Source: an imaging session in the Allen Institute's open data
# Somatostatin cells that follow the eyes, build up with repeats, or answer one picture only

A mouse runs in front of a blank grey screen, and most of the somatostatin cells in its visual cortex are quiet. Then its eye jumps sideways, and two neighbouring cells become about four times as bright. They do this after each of the eleven eye jumps in five minutes. When pictures begin to flash, the same two cells are active in the gaps between pictures, out of step with nearly all the others.

They are the most striking exceptions in a population that is often treated as one source of inhibition. Of 79 cells recorded together in this mouse, 53 formed a chorus that followed the flashes and answered the first few repeats of a picture more strongly than its first appearance. Nine were specialists for a single picture. Five, including the eye-movement pair, were active between pictures. The other twelve had little ordinary response to the flashes, although several responded strongly to a film. These names describe activity in one session and are not established cell types.

## The circuit and the experiment

Somatostatin (Sst) cells are inhibitory neurons. Other work has shown that they collect excitation from nearby pyramidal cells, through synapses that strengthen with repeated use, and return inhibition mainly to dendrites. They are themselves inhibited by VIP interneurons. They thus help decide how much incoming signal a pyramidal cell accepts.

The mouse was a four-month-old male whose Sst cells made the calcium indicator GCaMP6f. Seven planes were imaged about eleven times a second. They held 41 cells in primary visual cortex (V1, 75 to 350 µm deep), four of which may be only branches, and 38 in the neighbouring lateromedial area (LM, 75 to 275 µm deep). Activity is given as brightening, in percent of a cell's resting fluorescence, background included.

For an hour, one of eight natural pictures flashed for 250 ms every 750 ms, and the mouse earned water by licking when the picture changed. It knew the pictures from 18 earlier sessions. This was, however, the first session in which flashes were occasionally left out, 195 in all. Five minutes of grey screen came before and after the task, and ten showings of a 30-second film ended the session.

The mouse ran for 95% of the task. In the first half hour it detected 71 of 114 changes and licked on only 1 of 16 sham changes, although it cut short another 220 trials by licking too early. It then stopped working and ignored the remaining 173 changes.

## Two LM cells burst when the eye moves

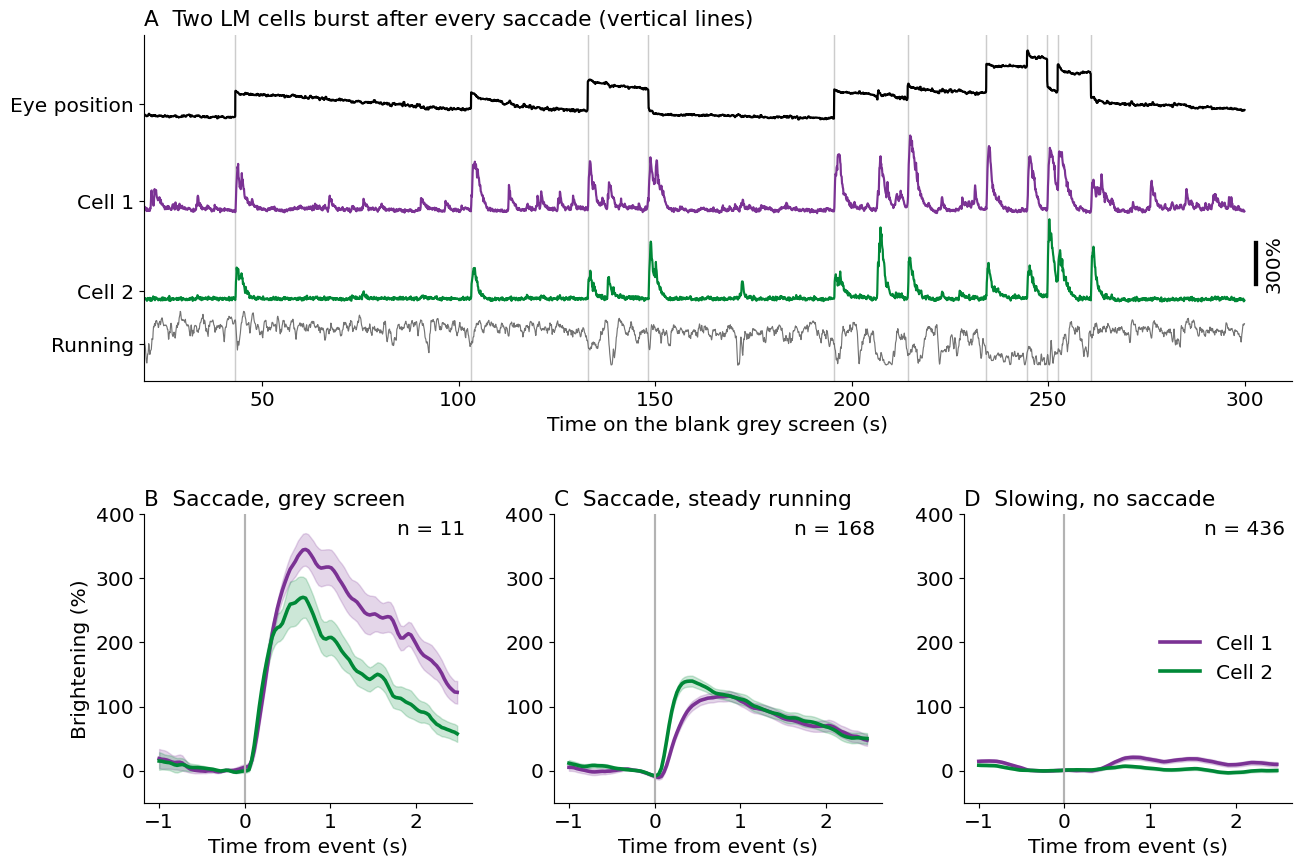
The two cells lay 45 µm apart, 275 µm deep in LM. On the opening grey screen both burst after all 11 detected saccades, the rapid jumps of the eye, in either direction (panels A and B). Their average brightening peaked at about 350% and 270%. It reached half height 0.2 to 0.3 s after the saccade and lasted for seconds. Of their 13 large joint bursts in that period, 11 followed a saccade.

Saccades often coincided with a dip in running speed, but the cells followed the eye. During the task, 168 saccades made at steady speed brightened them by 94% and 125% (panel C). In 436 slowdowns without a saccade they brightened by only 9% and 4% (panel D). Movement of the brain is an unlikely cause, since the tissue shifted sideways by only about a micrometre on average and the typical neighbouring cell changed by less than 1%. Nor were they one cell seen twice. Their activity on the grey screen correlated at 0.88, but they preferred different moments of the film, and their average film responses correlated at only 0.07.

Fainter changes after saccades were widespread. During the task 60 of the 79 cells rose and nine fell, but the typical flash-driven cell rose by only about 2%. Direction mattered to 40 cells, including the pair, which answered both directions but one more strongly. One superficial LM cell rose by about 50% after saccades one way and fell by about 20% after saccades the other way. Much of this is probably visual, because a saccade moves the picture on the retina. Flash-driven cells tended to favour saccades towards the gaze position at which pictures drove them best (rank correlation 0.68).

Mouse V1 is known to receive a non-visual saccade signal from the pulvinar nucleus of the thalamus, which drives neurons even in front of a grey screen (Miura and Scanziani, 2022). A similar input may reach the LM pair. A visual cause is also possible, because a saccade sweeps the edges of the monitor across the retina, and the bursts followed the movement. Either way, these two cells are placed to inhibit their targets just after gaze shifts.

## A chorus and nine specialists

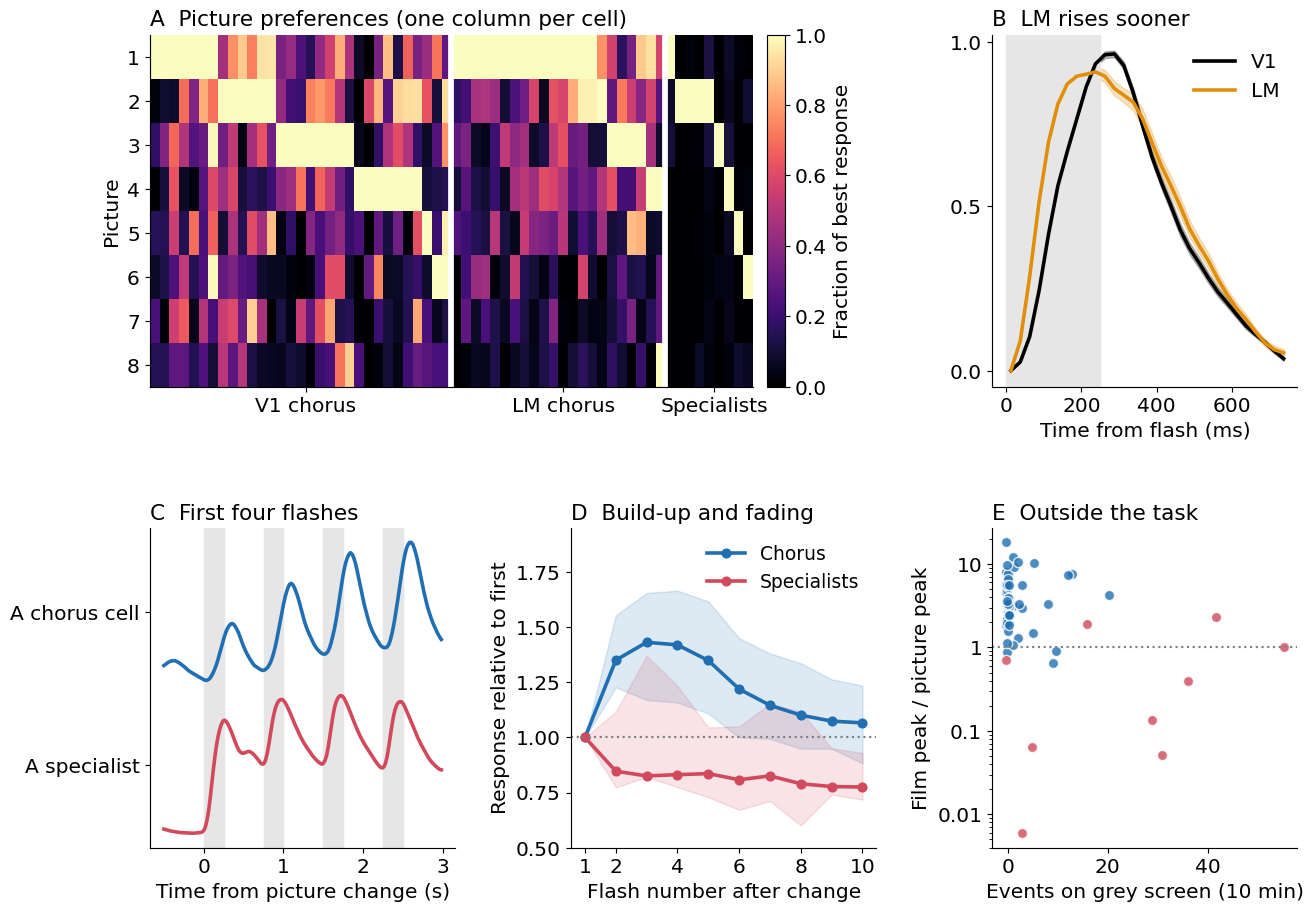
Sixty-two cells brightened clearly with the flashes, and they were far from indiscriminate (panel A). The typical cell gave more than half its best response to only two of the eight pictures. Preferences were stable between the first and second half hour, with a median correlation of 0.96. A single flash of population activity identified the picture 99% of the time on held-out trials, against a chance level of 12.5%. The inhibition these cells supply therefore has a different pattern for each picture.

Nine cells were extreme. Their second-best picture evoked less than 15% of their best response, whereas the median in the other 53 was 72%. Each of the nine kept its favourite all hour. Singled out by tuning alone, these specialists also differed from the chorus in other ways (panels C to E; values are medians).

Their best responses were larger, 73% against 21%. They were active without a stimulus, producing 29 calcium events in about ten minutes of grey screen, while 36 of the 53 chorus cells produced none. They were more independent: their fluctuations from flash to flash correlated with their area's average at 0.25, against 0.51 for chorus cells. And the film suited most of them poorly. Its best moment drove chorus cells 3.4 times as strongly as their best picture, but drove specialists only 0.4 times as strongly. One LM specialist brightened by about 500% for its picture and by 3% at most for the film.

The contrast is not simply one of strong and weak signals, because the 20 chorus cells with the largest responses behaved like the rest of the chorus. The boundary is imperfect, though. Three specialists answered the film at least as strongly as their picture. One resembled the chorus in nearly everything but tuning, and another appeared to be a cluster of fine branches with no cell body. Six of the nine lay in the shallowest planes, too few to establish a depth preference.

A plausible guess is that chorus cells pool many weak local inputs, while specialists depend on a few strong ones or have a high threshold. They could be different subtypes. The genetic line also labels some fast-spiking interneurons, about 3 to 10% of its cells depending on area and layer (Hu and colleagues, 2013), so a few unusual cells may not be true Sst cells.

## The chorus answers the first repeats more than the change

The mouse is rewarded for noticing the first flash of a new picture, yet that is not when the chorus is strongest (panels C and D above). For pictures that drove a cell well, the second flash added 34% more signal than the first, after allowing for leftover fluorescence. The increase was significant in 47 of the 53 cells. Responses peaked on the third and fourth flashes, about 40% above the first, and were nearly back to the starting size by the tenth. In longer runs they sank about 10% below it.

Licking and reward do not explain this, because the second flash was 40% stronger even after the mouse had quit. Two successive flashes in the middle of a run of repeats did not differ. Specialists mostly lacked the build-up. Their second response was a median 15% smaller than their first, with five of the nine declining significantly and two increasing.

Much of the build-up depended on recent activity, even when another picture had caused it. If the preceding picture had left a chorus cell quiet, the second flash of the new one exceeded the first by 56%. If the preceding picture had already been driving the cell, the gain was only 14%. A pause had the opposite effect: after one omitted flash, the next response was 22% smaller than usual, and it was smaller in 52 of 53 cells. This loss rests on the allowance for leftover fluorescence, since the cells rose almost as far as usual but from a lower start. Across all flash-driven cells, those that gained most from a repeat lost most from a pause (rank correlation 0.68).

This resembles the known strengthening of excitatory synapses onto Sst cells, here with a memory of about a second. Release from VIP inhibition could contribute. So could the indicator, which responds more steeply when calcium is already raised, so the size of the effect in spikes is uncertain. If the firing follows the fluorescence, a new picture gets one flash of relatively light dendritic inhibition before the chorus builds up against its first repeats.

## Five cells live in the gaps

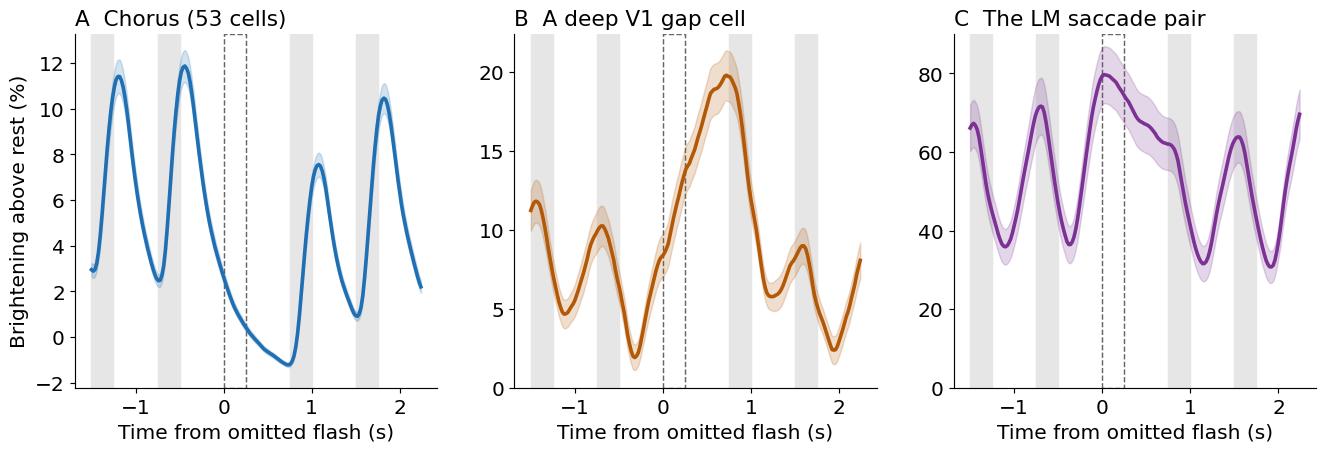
When a flash was omitted (dashed box; grey bars are real flashes), the chorus simply faded (panel A). None of the 62 flash-driven cells rose significantly. This agrees with the larger survey to which this session belongs, in which images activate Sst cells and omissions activate VIP cells (Najafi, Russo and Lecoq, 2025).

Five cells ran in the opposite phase. They were dimmest 0.35 to 0.5 s after a picture appeared and brightest around the start of the next flash. Two were the LM saccade pair, which sagged slowly when that flash failed to come (panel C). The other three were in V1, and they kept climbing. The clearest, 350 µm deep, rose from 8% to 19% above rest during the omission and fell when the next picture arrived (panel B). Its neighbour gained only two or three percentage points. Both of these deep cells still climbed on omissions far from any lick or saccade. The third, a superficial cell, did not do so reliably.

Because the mouse had never met omissions before, it is tempting to call this surprise. But the climb began in ordinary gaps too, before anything unexpected had happened. The gap cells also cared which picture was being repeated. The superficial one was four times as active between flashes of its favourite as between flashes of any other, and this took several repeats to develop. It stood about 30% above rest after the first flash and 120% after the fifth.

All five were brighter between flashes of their preferred pictures than on the long grey screens, so they were doing more than returning to rest. One possibility is a rebound: a picture suppresses the cell, its removal makes the cell overshoot, and an omission lets the overshoot run longer. Another is that the cells anticipate the next flash. Because the picture just seen was nearly always the one to come, this session does not separate the two.

## V1 and LM have partly separate choruses

The two areas differed in taste and in timing. Sixteen of the 26 flash-driven LM cells preferred the same picture, whereas no picture won more than 9 of the 36 in V1. LM cells also reached half their peak sooner, at a median of 88 ms against 131 ms in V1 (panel B of the second figure), although LM is the later stage of the visual pathway. The lead held among cells preferring the same picture, and every LM plane was faster than every V1 plane. The two responses decayed together, which argues against a clock error.

This does not show that vision reaches LM first. LM cells responded abruptly, while V1 cells kept building throughout the flash, as they might if their inputs needed longer to strengthen. Each area was also sampled at only one site, so the part of each picture that it viewed could explain both differences.

Cells shared their fluctuations mainly within an area. Across repeats of the same picture, pairs of chorus cells correlated at 0.22 within LM, 0.14 within V1 and 0.08 between areas, against zero for time-shifted activity. Nearby cells and similarly tuned cells were more tightly linked, and the coupling extended across depths. Accounting for running, pupil, gaze, licking and brain motion lowered the values only to 0.18, 0.12 and 0.08. Stronger correction for background fluorescence changed them little. Each chorus probably listens to a common pool of local excitatory cells, with a weaker influence spanning both areas.

## Responses shrink early, and running adds little

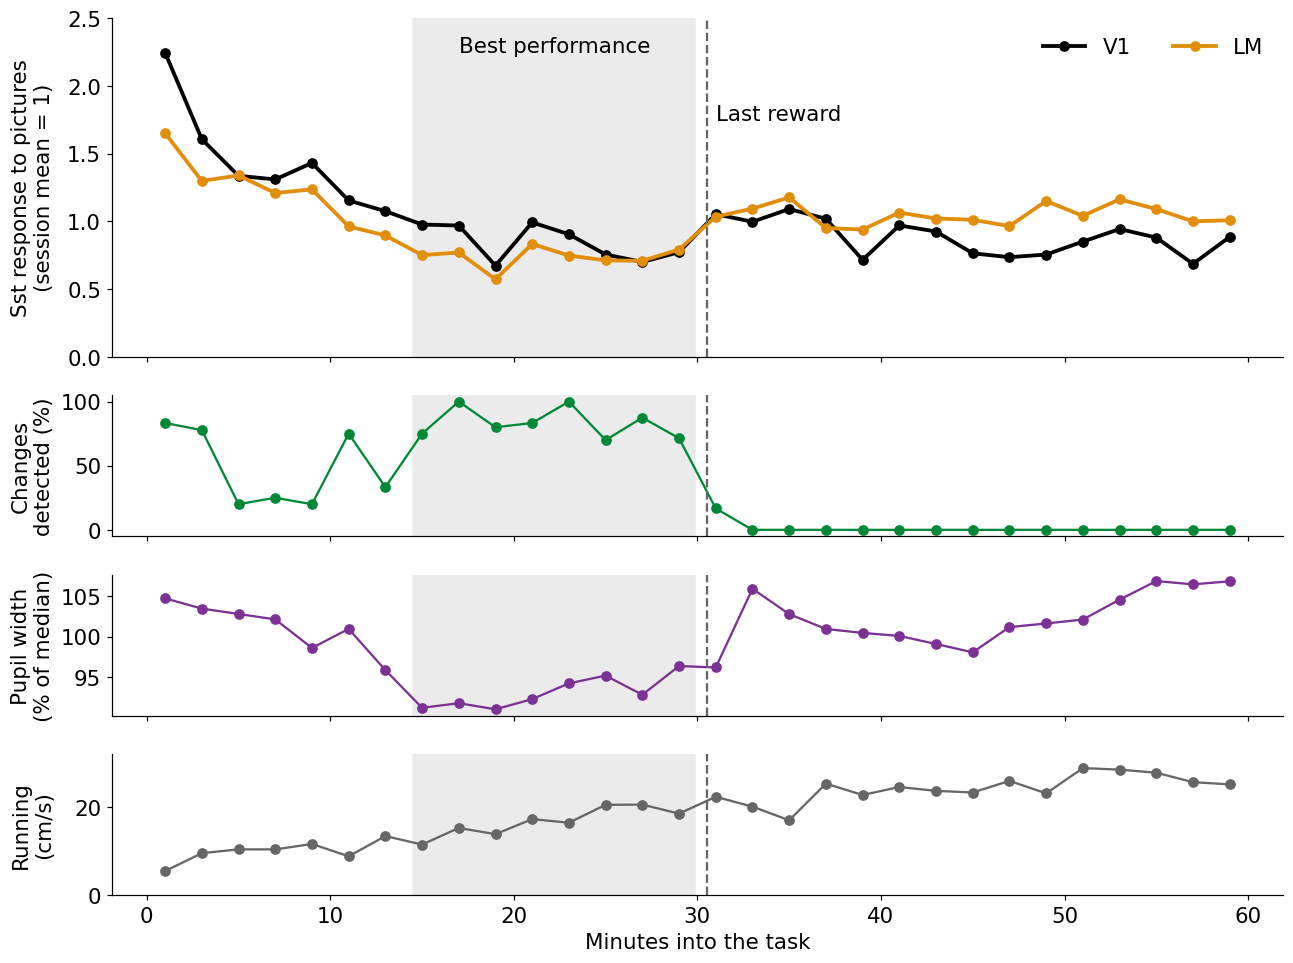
Picture responses were largest when the task began. Between minutes 15 and 30, when the mouse detected 45 of 52 changes, they stood at 60% of their size in the first five minutes. They fell in 56 of the 62 cells. The fall remained at similar running speeds, at similar gaze positions and away from licks. It also occurred in the two 175 µm planes, whose resting brightness hardly changed, so fading or drifting focus cannot be the whole cause. The few deep V1 cells did not share it.

One might conclude that attention to the task suppresses Sst cells, but quitting restored only part of the loss. Comparing flashes at the same place in a run of repeats, responses in both areas stepped up by about 17% in the seven minutes after the mouse quit. Over the whole second half hour the median cell gained only 4%. LM cells gained about a quarter and V1 cells nothing, and the LM gain weakened when running speed or gaze was matched. Minute by minute, response size followed pupil width, with a correlation of 0.73 once steady drift was removed and about 0.45 once the steep early decline was removed too. Habituation combined with changing arousal is a plausible account, though time, engagement and running changed together, and the pupil measure also varied with gaze.

Running had a small and mostly positive effect. Faster running went with clearly larger responses in 39 of the 79 cells and smaller ones in eight. Between about 11 and 28 cm/s the median flash-driven cell gained 12%, more in V1 (13%) than in LM (5%), with individual cells losing or gaining up to about a third. The direction agrees with reports that locomotion boosts Sst cells during visual stimulation (Pakan and colleagues, 2016; Dipoppa and colleagues, 2018). This mouse rarely stood still, so the full difference between rest and running may be larger.

## Several quiet cells were waiting for something else

Twelve cells had little or no ordinary flash response. Five of them, all in LM, responded reliably to particular moments of the film, with peaks from 55% to nearly 400%. Eight pictures were too narrow a test for them. Two more had weaker or irregular film responses. The film was an effective stimulus generally, and 62 of the 79 cells repeated their pattern from one showing to the next with a correlation above 0.5. In V1 the first showing evoked only half the response of later ones. This could be another build-up with repetition, but the mouse had also slowed down.

Only five cells, 6% of the sample, stayed below 10% average brightening for everything shown. All five had spontaneous events, so they were alive and visible. One superficial LM cell produced about ten events a minute on the final grey screen and one every three minutes during the task. Visual stimulation may inhibit such cells, perhaps through other interneurons, but that is a guess. Cells that never fire are easily missed by this kind of imaging, so 6% may be an underestimate.

An average over these 79 cells would show the familiar Sst response, rising with pictures and fading without them. In this mouse that average describes about two thirds of the cells. The rest were active at other times: for one particular picture, in the pause after a picture, at one moment of a film, or just after the eyes moved.

